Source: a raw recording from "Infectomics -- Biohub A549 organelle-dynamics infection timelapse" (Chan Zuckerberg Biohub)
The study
Live A549 human lung adenocarcinoma cells carrying fluorescent reporters are filmed by light-sheet and label-free microscopy, either uninfected or exposed to virus. With this marker the archive holds 45 dengue virus fields (MOI 5, five wells) and 9 uninfected fields (one well).

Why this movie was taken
It is one of many fields recorded to follow cell organisation over time, not chosen for what it shows; it may be uneventful. This field had dengue virus at MOI 5, added before filming. Left: fluorescence; green is G3BP1, a cytosolic protein that gathers in stress granules; magenta is pAL40, a viral infection reporter. From general knowledge, not the record, such sensors are anchored in the endoplasmic reticulum and move into the nucleus once cut by the viral protease. Right: label-free phase of the same field, one plane. 67 frames, 30 min apart, 5 to 38 h after infection (archive timing); 0.227 µm per pixel. Fluorescence is a projection that may not span the cells' whole depth, shown with gamma 0.7 and fixed contrast; the brightest parts can saturate. Bleaching, drift and focus are uncorrected.

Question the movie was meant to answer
Do the distributions of G3BP1 and the infection reporter, and the cells' shape and number, change over this period, and if so when and in which cells?

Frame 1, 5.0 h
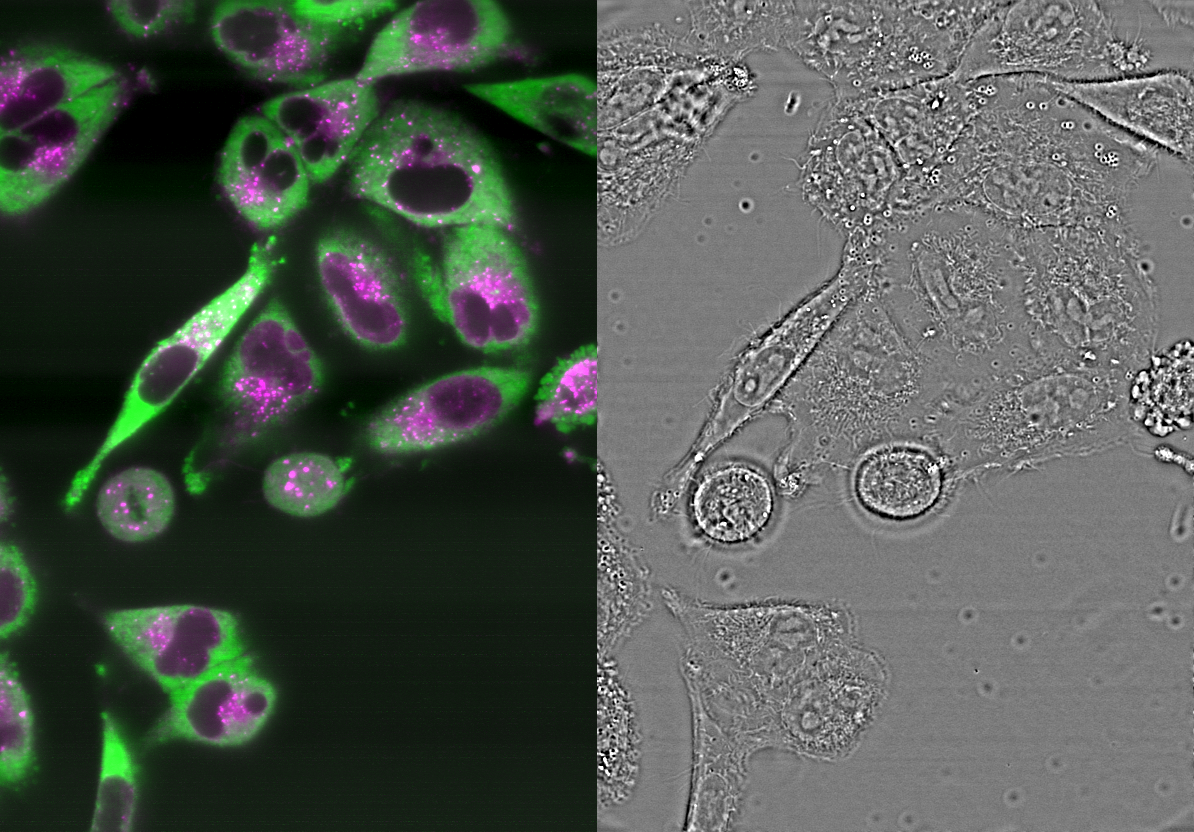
These are A549 lung epithelial cells five hours into exposure to dengue virus, with no granule response visible. G3BP1 is an RNA-binding protein that condenses with mRNAs into stress granules when translation initiation stalls and mRNAs leave polysomes. Here it fills the cytoplasm smoothly and is excluded from interphase nuclei, with no clear granules. That alone does not prove normal translation, because dengue can repress host translation while suppressing granules (PMC5225315).

Dengue enters through endosomes and translates its genome at the ER into a polyprotein, which its NS2B-NS3 protease helps cut. If pAL40 works like related sensors (PMC9640912), that protease would release it into the nucleus. Now pAL40 sits mostly in clustered puncta beside the nucleus, probably in Golgi or lysosomal compartments, with only a weak, variable nuclear signal. That fits little protease activity so far, and uninfected fields look the same, so the faint nuclear signal is probably baseline.

Most cells are spread and attached, and several have lobed or multiple nuclei. Two have rounded up, and G3BP1 extends throughout them with no nuclear outline, as expected once the envelope breaks down in mitosis; one excludes G3BP1 from a central patch, probably its chromosomes. A granular, blebbed cell at the edge still holds both reporters, so blebbing alone does not mark it as dying. The experiment asks whether infection relocates pAL40, condenses G3BP1, or kills cells.

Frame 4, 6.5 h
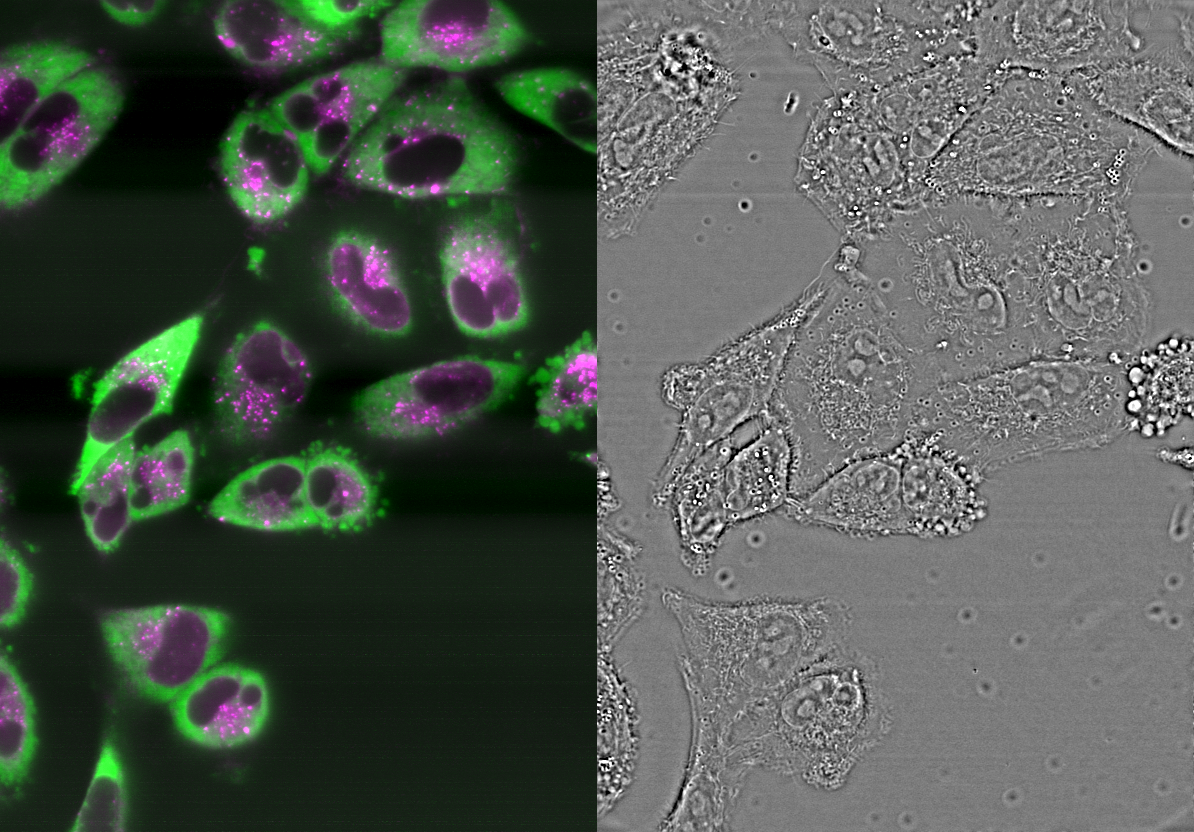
Both rounded cells have divided, confirming that they were in mitosis and adding two cells to the field. By 5.5 h each had become a pair of daughters, and G3BP1 is again excluded from their nuclei, so the envelopes have re-formed. The daughters bleb as they re-attach, which is common after cytokinesis while the actomyosin cortex is still contractile and loosely held to the membrane. By 6.5 h one pair has mostly flattened, while one daughter of the other is still blebbing. Several daughters show more than one nuclear lobe, perhaps from uneven envelope reassembly or missegregation.

The elongated cell beside them let go of its far attachment by 6.0 h, leaving thin retraction fibres and a G3BP1-containing fragment, then shortened and broadened. This looks like ordinary migration.

G3BP1 stays diffuse and pAL40 stays in perinuclear puncta with no clear nuclear gain, so neither reporter shows a response to infection yet. Whether the dividing cells are infected cannot be told.

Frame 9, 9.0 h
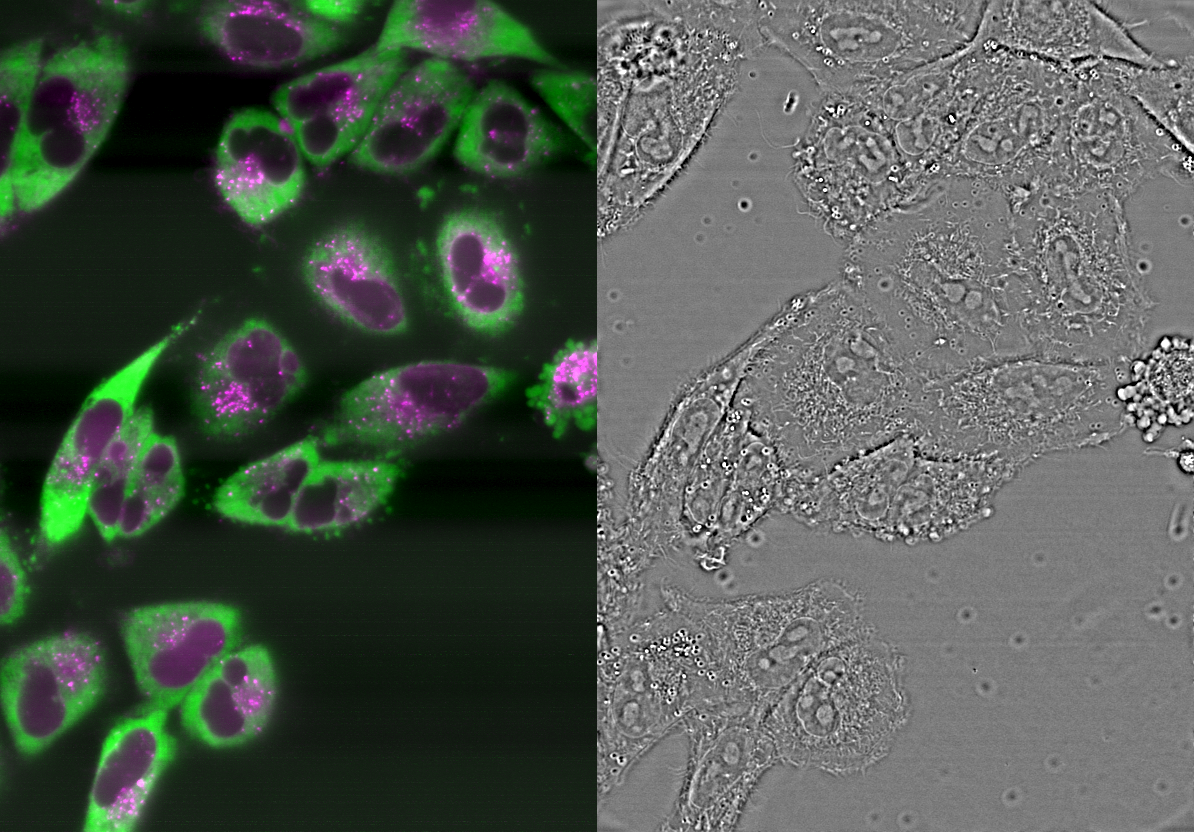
The cell cycle is still running four hours into filming. A spread cell in the upper cluster rounded up by 7.5 h, held by retraction fibres. G3BP1 reached its centre inside a dark ring, probably chromosomes in prometaphase or metaphase seen end-on, while its pAL40 puncta scattered around them. By 8.0 h it was two daughters with G3BP1-excluding nuclei, and by 9.0 h they had flattened, with their pAL40 puncta regrouped beside the nuclei.

The earlier daughters settled more slowly: the pair I called mostly flattened at 6.5 h blebbed again at 7.0 h, as did its neighbours, before both largely re-spread by 8.0 h. Their cortex probably stayed contractile while adhesion matured; their lobed nuclei persist.

Motility continues too: the elongated cell re-stretches, two cells move further into view, joining the lower cluster, and one cell there ruffles its free edge.

G3BP1 remains diffuse and pAL40 shows no consistent nuclear rise, so there is still no visible sign of viral protease activity or translation arrest.

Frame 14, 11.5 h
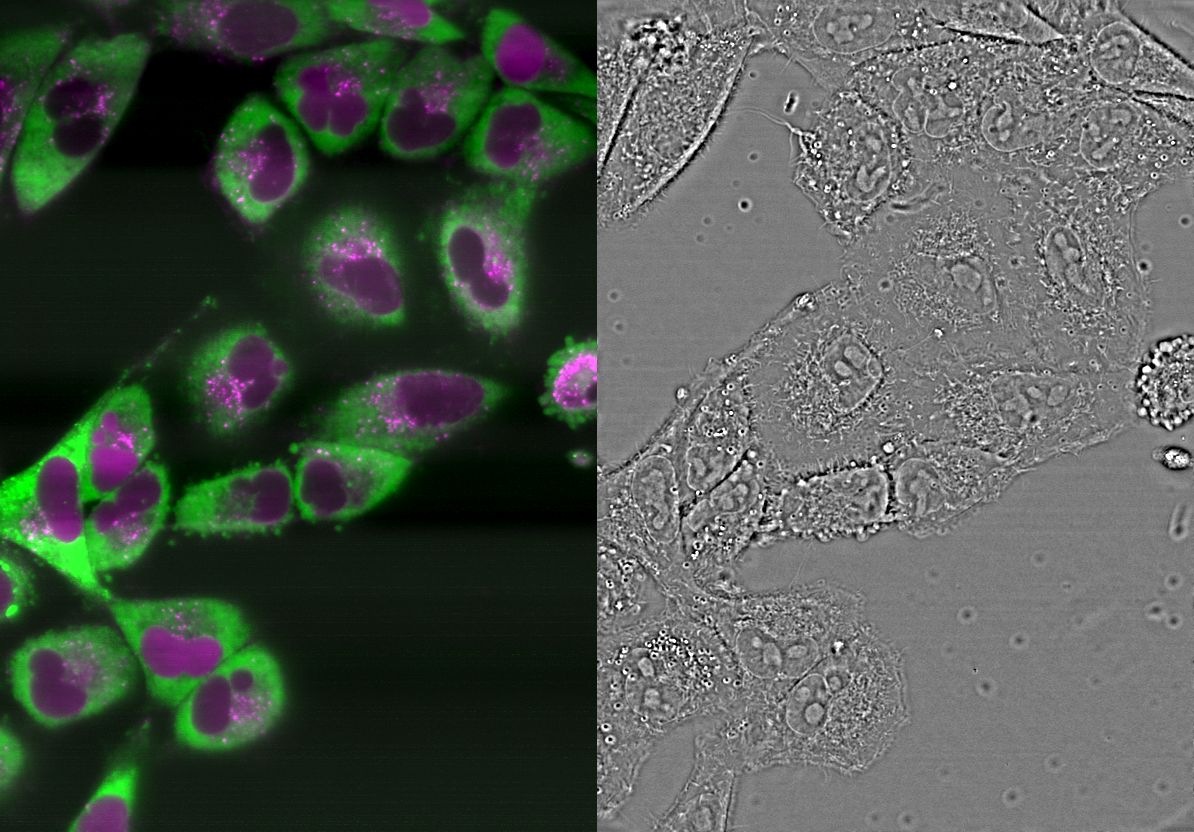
A subset of cells now appears to be accumulating nuclear pAL40, the first change consistent with viral protease activity; a related dengue sensor began entering nuclei about 8 h after infection (PMC9640912). The rise builds gradually from 9 to 10 h. It is clearest in the upper-middle cell of the lower cluster and in one daughter beside the elongated cell; other nuclei, such as those of the separate daughter pair, stay dim. This unevenness argues against a field-wide brightness change and probably reflects infections progressing at different rates, though cell thickness or reporter level could contribute. Perinuclear puncta persist, so they may be a pool that is not readily cleaved.

Mitosis probably speeds the shift in one cell. An upper-edge cell with a dim nucleus rounds by 10.0 h with pAL40 spread through it, and by 10.5 h two cells lie there, the more visible one already with a pAL40-filled nucleus. Reporter cleaved beforehand may have been captured as the envelope re-formed.

G3BP1 stays diffuse even in these cells, giving no sign of stress granules; this alone cannot show whether the virus suppresses them. The elongated cell broadens toward the lower cluster, and the daughter pairs keep re-spreading, so adhesion and motility continue.

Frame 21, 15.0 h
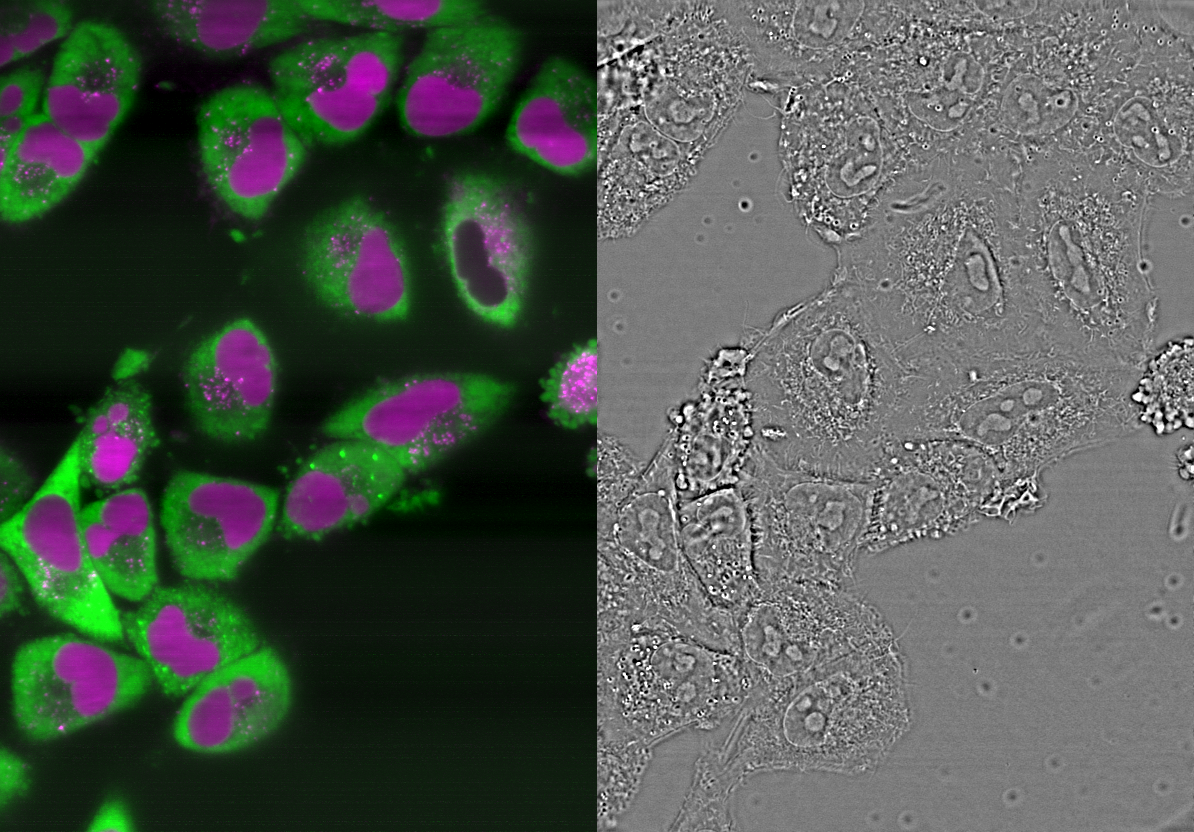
Viral protease activity now appears widespread. Nuclear pAL40 rises steadily in almost every cell, including the separate daughter pair that was dim at 11.5 h. One spread cell in the upper cluster keeps a dark nucleus and perinuclear puncta, arguing against a global brightness change; it may be uninfected or lagging. Puncta become about a quarter fewer as nuclei brighten, but they fall about as much in uninfected fields, so their fading does not show that the sensor is being used up.

G3BP1 begins condensing in a few cells. The early pAL40-positive cell of the lower cluster has clear granules by 13.5 h, a peak at 14.0 h, and smaller ones by 15.0 h; the outer cell of the separate pair forms them by 14.5 h and keeps them. These are probably stress granules, perhaps from viral RNA activating PKR and stalling initiation. Both followed nuclear pAL40 gain, so suppression is not complete.

An upper-edge cell, nearly free of nuclear pAL40 at 11.5 h, rounds at 12.0 h and divides by 12.5 h into two daughters that already show it. As in the division at 10 h, mitosis may let cleaved reporter reach the nucleus. By 15.0 h the pAL40-bright daughter beside the elongated cell shrinks and blebs, leaving a fragment: retraction or early injury.

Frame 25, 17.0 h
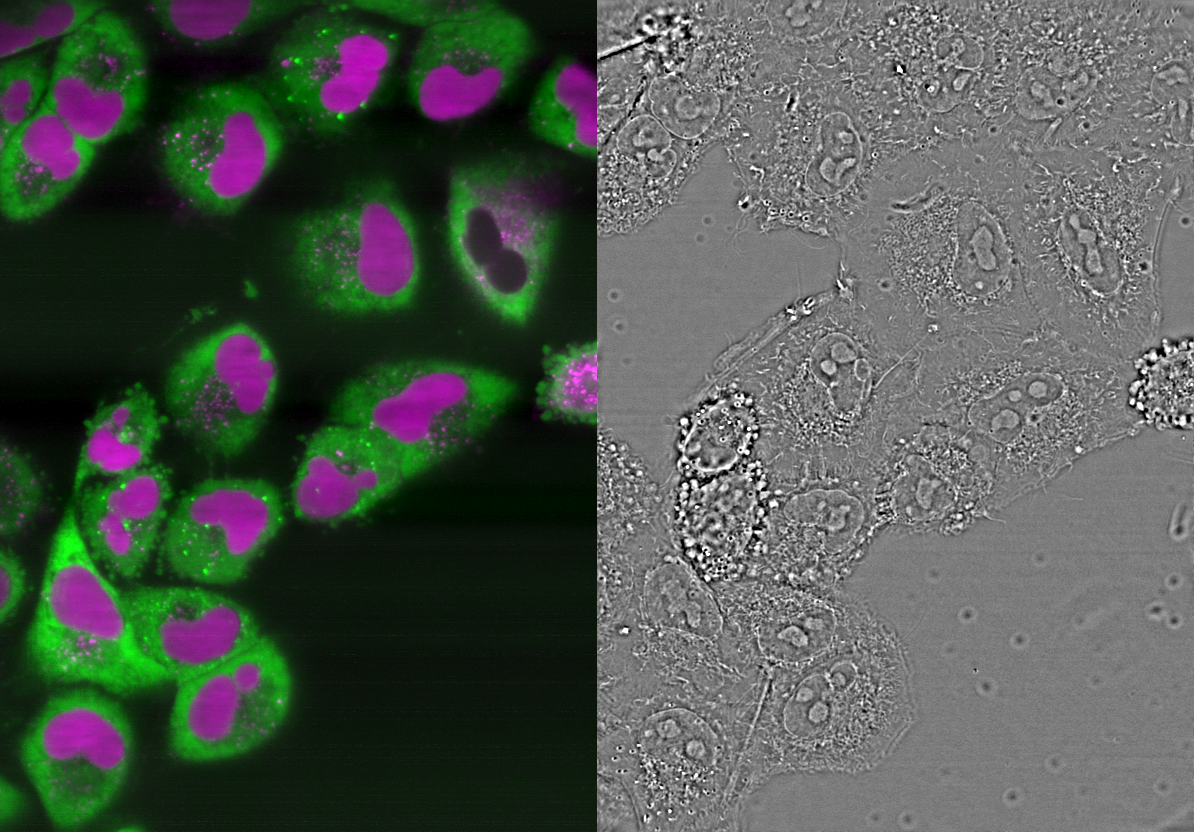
G3BP1 granules now come and go in short, unsynchronised episodes across many pAL40-positive cells, probably marking bouts of stalled initiation. The kidney-shaped nucleus belongs to the inner daughter of the separate pair: its G3BP1 is nearly smooth until 16.0 h, fills with granules at 16.5 h and still holds many, somewhat fewer, at 17.0 h. The daughters beside the elongated cell form granules at 16.0 to 16.5 h and largely lose them; an upper-edge cell with a lobed nucleus peaks at 16.5 h. The outer daughter of the separate pair, ahead of its sister by two hours, has smaller granules by 17.0 h, so sister cells keep separate schedules. In hepatitis C infection, PKR drives granule assembly and GADD34 reverses it, making granules oscillate. Dengue, in contrast, kept eIF2α phosphorylation at baseline in liver cells (PMC5225315), so that loop is only a guess here, and smooth G3BP1 need not mean normal translation. The cell with the pAL40-dark nucleus forms no clear granules, linking the response to infection.

Both daughters beside the elongated cell now shrink and bleb heavily, the lower one from 16.0 h. Their nuclei still exclude G3BP1 and hold pAL40, arguing against mitosis and rupture; strong cortical contraction fits, and re-spreading is possible. Nuclear pAL40 otherwise persists.

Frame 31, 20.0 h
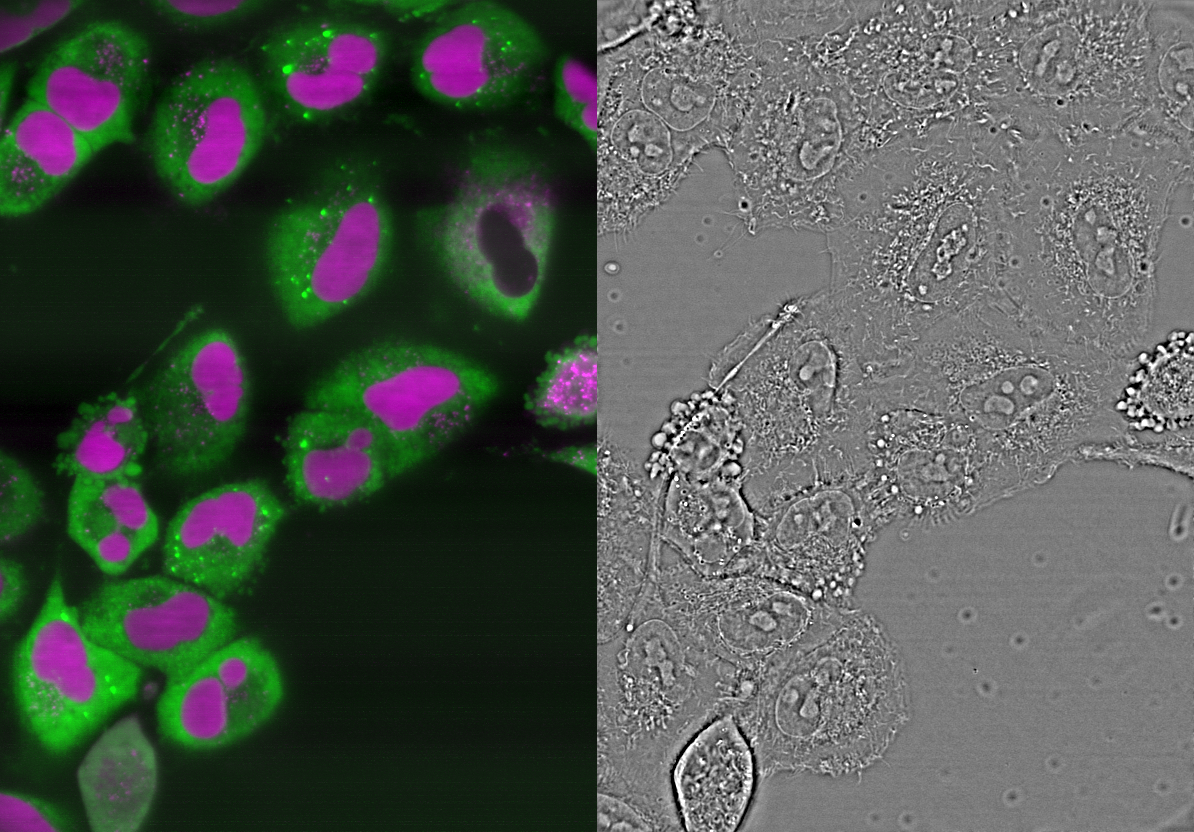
G3BP1 granules are cycling within single cells, and a pAL40-positive cell is probably entering mitosis. The kidney-nucleus cell keeps some granules until 17.5 h, is nearly smooth from 18.0 to 19.5 h, then refills at 20.0 h. This second episode strengthens the idea of assembly and reversal, though translation itself is not measured. The outer daughter of the separate pair keeps strong granules around 18.0 to 18.5 h, while the cell beside the pAL40-dark one, previously smooth, and the bright triangular cell form granules by 19.5 h. The lobed-nucleus cell near the upper edge has kept its granules since 16.5 h, so not every response is brief. The pAL40-dark cell still forms none.

The bottom cell narrows to a spindle by 19.0 to 19.5 h with its nucleus intact. At 20.0 h its nuclear outline vanishes and both signals turn pale and evenly mixed, while phase shows a sharp, smooth cell body. Envelope breakdown with rounding would mix the two proteins and lift much of the cell out of the projected depth, as in the earlier divisions; sudden membrane rupture is the alternative.

Both blebbing daughters smooth and re-spread by 18.5 h, so their contraction was reversible. The upper one blebs again from 19.5 h, suggesting recurrent cortical contraction.

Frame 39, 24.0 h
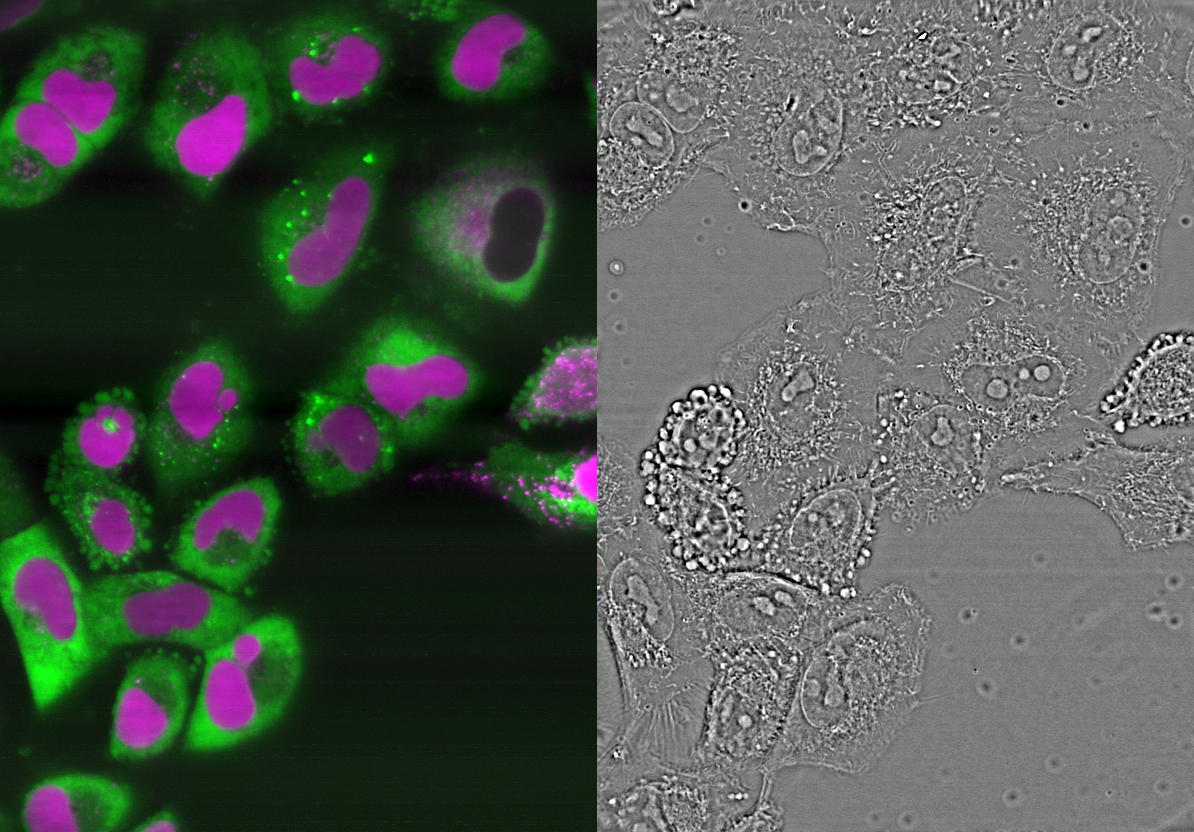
An infected-looking cell has divided. The bottom cell that turned pale at 20.0 h becomes two pale bodies at 20.5 h, and by 21.0 h two cells with pAL40-filled, G3BP1-excluding nuclei replace them, so it was in mitosis and nuclear import has resumed. Viral protease activity does not prevent division here.

Stress granules keep following separate courses. The kidney-nucleus cell clears its second episode by 21.5 h and stays smooth, and the cell beside the pAL40-dark one keeps granules throughout. The smaller cell of the touching pair, which is the outer daughter followed since 5.5 h, has many granules at 21.5 h, fewer at 22.5 h and many again by 24.0 h. Its larger neighbour passes through one episode, granular at 21.0 to 21.5 h and smooth by 24.0 h. In the smaller cell and the one beside the pAL40-dark cell, nuclear pAL40 dims, perhaps because arrested translation limits new reporter, although the early pAL40-positive cell of the lower cluster dims just as much while smooth. The pAL40-dark cell remains granule-free.

Both daughters beside the elongated cell bleb continuously from 21.0 h, retaining G3BP1 and distinct nuclei: sustained cortical contraction, without visible rupture.

